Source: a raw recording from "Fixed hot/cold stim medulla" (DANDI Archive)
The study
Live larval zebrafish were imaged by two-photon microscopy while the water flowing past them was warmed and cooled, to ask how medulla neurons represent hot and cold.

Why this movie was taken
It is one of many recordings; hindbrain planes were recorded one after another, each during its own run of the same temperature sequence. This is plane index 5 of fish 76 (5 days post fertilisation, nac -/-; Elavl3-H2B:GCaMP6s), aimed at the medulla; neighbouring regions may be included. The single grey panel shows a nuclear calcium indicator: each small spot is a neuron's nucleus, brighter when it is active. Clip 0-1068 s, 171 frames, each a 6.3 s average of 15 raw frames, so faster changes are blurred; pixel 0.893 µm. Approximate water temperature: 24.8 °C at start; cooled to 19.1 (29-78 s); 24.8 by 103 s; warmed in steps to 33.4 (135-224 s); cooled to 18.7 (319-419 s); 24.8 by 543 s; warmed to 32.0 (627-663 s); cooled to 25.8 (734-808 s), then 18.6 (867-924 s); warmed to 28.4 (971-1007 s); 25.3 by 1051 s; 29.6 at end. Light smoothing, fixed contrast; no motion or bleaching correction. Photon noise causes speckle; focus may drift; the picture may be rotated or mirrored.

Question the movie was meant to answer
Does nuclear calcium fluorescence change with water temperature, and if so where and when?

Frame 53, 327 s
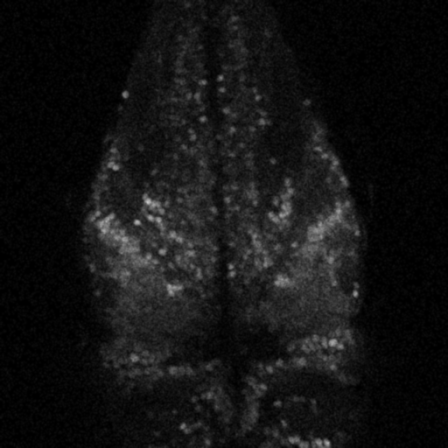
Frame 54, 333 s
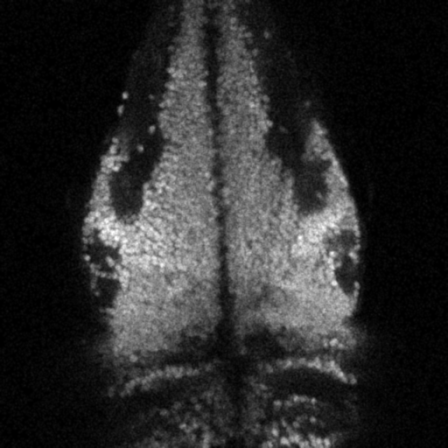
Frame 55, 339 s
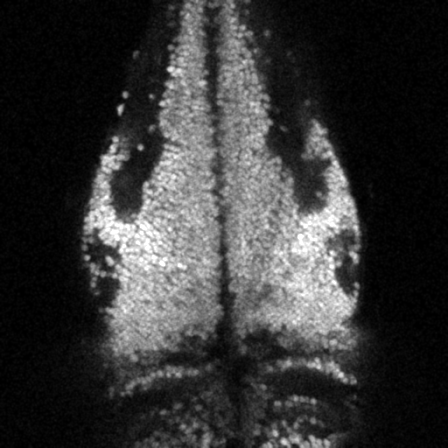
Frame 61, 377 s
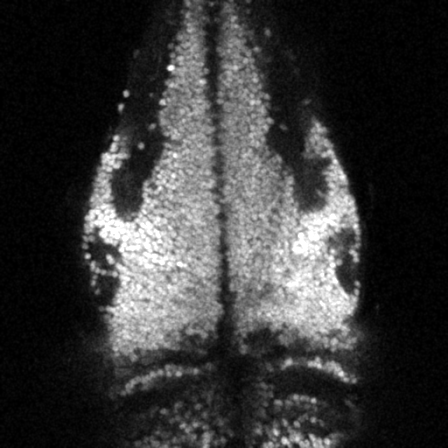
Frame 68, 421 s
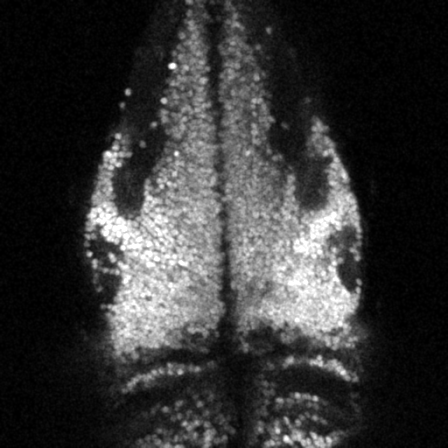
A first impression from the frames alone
Brain-wide calcium surge with a minute-long plateau, starting about 14 s after cooling from the hottest water began. Seen: within one 6 s frame almost every nucleus rises severalfold, keeps rising in the next frame, and stays loaded until about 420 s while the water falls from about 30 to 19 °C. A sensory code or a brief swim bout should not recruit nearly every neuron or hold them this long. Seizure-like firing or heat-primed spreading depolarization is inferred. According to the summary, another plane of this fish surged within both hot holds, so heat exposure probably matters more than the start of cooling, although release from heat could be the trigger here.

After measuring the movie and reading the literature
Nearly every imaged neuron surges around warm-water holds
In two of four recordings from one young zebrafish, more than nine in ten imaged hindbrain and midbrain cells suddenly filled with calcium for minutes during, or just after, a warm spell and then recovered, which looks like an abnormal brain event rather than a code for temperature, though its cause was not tested.

Untested first: nothing here records voltage, extracellular potassium, heartbeat or tail movement, and there is no heat-free control run. Mechanism and cause are therefore inference.

What is seen is solid. In plane 5 of fish 76 the field brightens threefold in one 6.3 s frame and further in the next. Among 369 ROIs chosen on the quiet image, 96% rise above twice their low level together, and 97% of 750 tissue blocks do. Empty corners do not change, the picture moves less than a pixel, and cells differ fourfold in gain, so a laser or detector step is excluded.

The same kind of event occurs in one of five other movies, plane 7 of this fish, twice, at 93-94% recruitment. The other four movies, including planes 1 and 4 of the same fish, reach at most 58%. So the count is three events, two of four planes, one of three fish. All three onsets fall in a hot hold or within 20 s of its end (circular-shift chance 0.015, window chosen afterwards). Both plane 7 onsets are in steady heat, so cooling is not required. Heat is not sufficient either: same-fish planes and a warmer fish 89 had none.

Several results cut against a simple heat story. Fish 89 shows a brief partial burst at 339 s, just when plane 5 surges, and another at 791 s; streaked frames suggest movement. An ordinary response to cooling or flow may thus have ignited plane 5. The plateaus do not end at one temperature: two end near 18.5 °C and one near 25 °C. Midbrain leads in both plane 7 events, but plane 5 shows only a slight lead and no smooth front.

Averaging matters. It could not create a 93-97% rise lasting minutes, since quiet frames and other movies were averaged alike. It does hide onset order within a frame and, with a slow nuclear indicator, could fuse repeated seizure discharges into one plateau. The display clips under 1% of pixels.

The best reading is a reversible pathological mass event, either spreading-depolarization-like or seizure. The nearest opened paper shows drug-induced larval seizures recruiting over 90% of neurons front to back, once or twice a minute. A calcium wave after cardiac arrest is also known, but late and hindbrain-first. What may be new is single minutes-long plateaus around 30-33 °C water without a convulsant. A paper on larval brain failure in warming, which I could not open, might already cover that. The raw 2.4 Hz frames and the plane 6 run are the next checks.

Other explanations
(1) Generalized seizure, about 40%. For: abrupt near-total recruitment; PTZ seizures involve over 90% of neurons in the field and spread anterior-to-posterior, as in 2 of 3 events here. Against: PTZ events recur 1-2 per minute, these are single plateaus; but slow nuclear GCaMP6s and 6.3 s averaging could merge discharges.
(2) Hypoxic or circulatory failure as trigger (compatible with either), about 20%. For: calcium wave after cardiac arrest in larvae; a paper citing Andreassen 2022 says larval warming tolerance is oxygen-limited. Against: arrest wave is about 1801 s late and hindbrain-first with overload; here recovery, and midbrain first in plane 7. No heartbeat readout.
(3) Release from heat, or a struggle/flow response that ignited the event. For plane 5 about 30%: fish 89 bursts at 339 s, with 49-54% of sites rising 1.5-fold, and again late in the other cooling at 791 s. Not general: both plane 7 onsets are in steady heat; planes 1 and 4 show no burst at 333-352 s (median x1.15 and x1.13).
(4) Purely ordinary swim or struggle response, under 5%. Fish 89's bursts may be this kind: streaked frames suggest motion; also at 106 and 992 s. They last one or two frames and reach at most 58% of ROIs, against minutes and 93-97%. I earlier called matched times in other fish empty; that was wrong for fish 89.
(5) Temperature dependence of GCaMP6s, under 2% as cause. Event-free planes brighten gradually x1.2-1.5 at the first cooling; fish 89 reaches x1.74 at the later one. It may shape the plateau.
(6) Laser, gain, focus or splice step, under 1%: flat background, sub-pixel shift, unequal gains, regional delay.

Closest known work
Nearest opened: PMC6424556, PTZ seizures with GCaMP6f and LFP. Same: recruitment of over 90% of neurons and front-to-back order (2 of 3 events here). Differs: drug-induced, 1-2 events per minute. Left as new: minutes-long single plateaus without a convulsant, around water of about 30-33 °C.
PMC5583756 (opened): cardiac arrest causes a brain-wide calcium wave in HuC:GCaMP5 larvae. Differs: induced arrest, about 30 min latency, hindbrain-first, overload and apoptosis.
PMC9139036 (opened): nuclear GCaMP6s under PTZ; caudo-rostral ictal wave, midbrain most strongly recruited. Differs: convulsant, direction opposite to plane 7.
PMC12308358 (opened): neural failure in warmed trout; it describes Andreassen et al. 2022 (PMC9522358, not open), oxygen limits larval zebrafish brain function during warming. Probably closest on heat, unread; from memory it reports brain-wide depolarization near the upper thermal limit (about 40 °C), a lead only, and it could remove most novelty.
PMC5579280 (opened): spreading depolarization starts chill coma in locusts. Differs: cold, insect, potassium recorded.
PMC6899022 (not opened, abstract): light-induced reflex seizures in GABRG2 mutants.

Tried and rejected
Gain or laser step, drift, saturation: rejected. Smooth wavefront in plane 5: not found (R2 0.01 at frame 54; the frame 55 gradient mixes in plateau growth). Plateau lasting until a set water temperature: dropped. Two events end together despite starts 100 s apart (half-maximum about 464 s), but the third is lost at about 25 °C, and time from cooling onset to half also differs (146, 153, 195 s; the third overlaps the cold response). Lasting loss of temperature responses: first suggested by near-zero pattern correlations in planes 5 and 7; better alignment restored plane 5's coarse cold pattern (0.78), but its hot pattern (0.12) stayed low, as in surge-free fish 89 (0.09), and plane 7's cold one is weak (0.31); left open. Unregistered cold/heat cell comparison not used. Plane 7 second-event plateau CV in a check includes an onset frame and is not used.

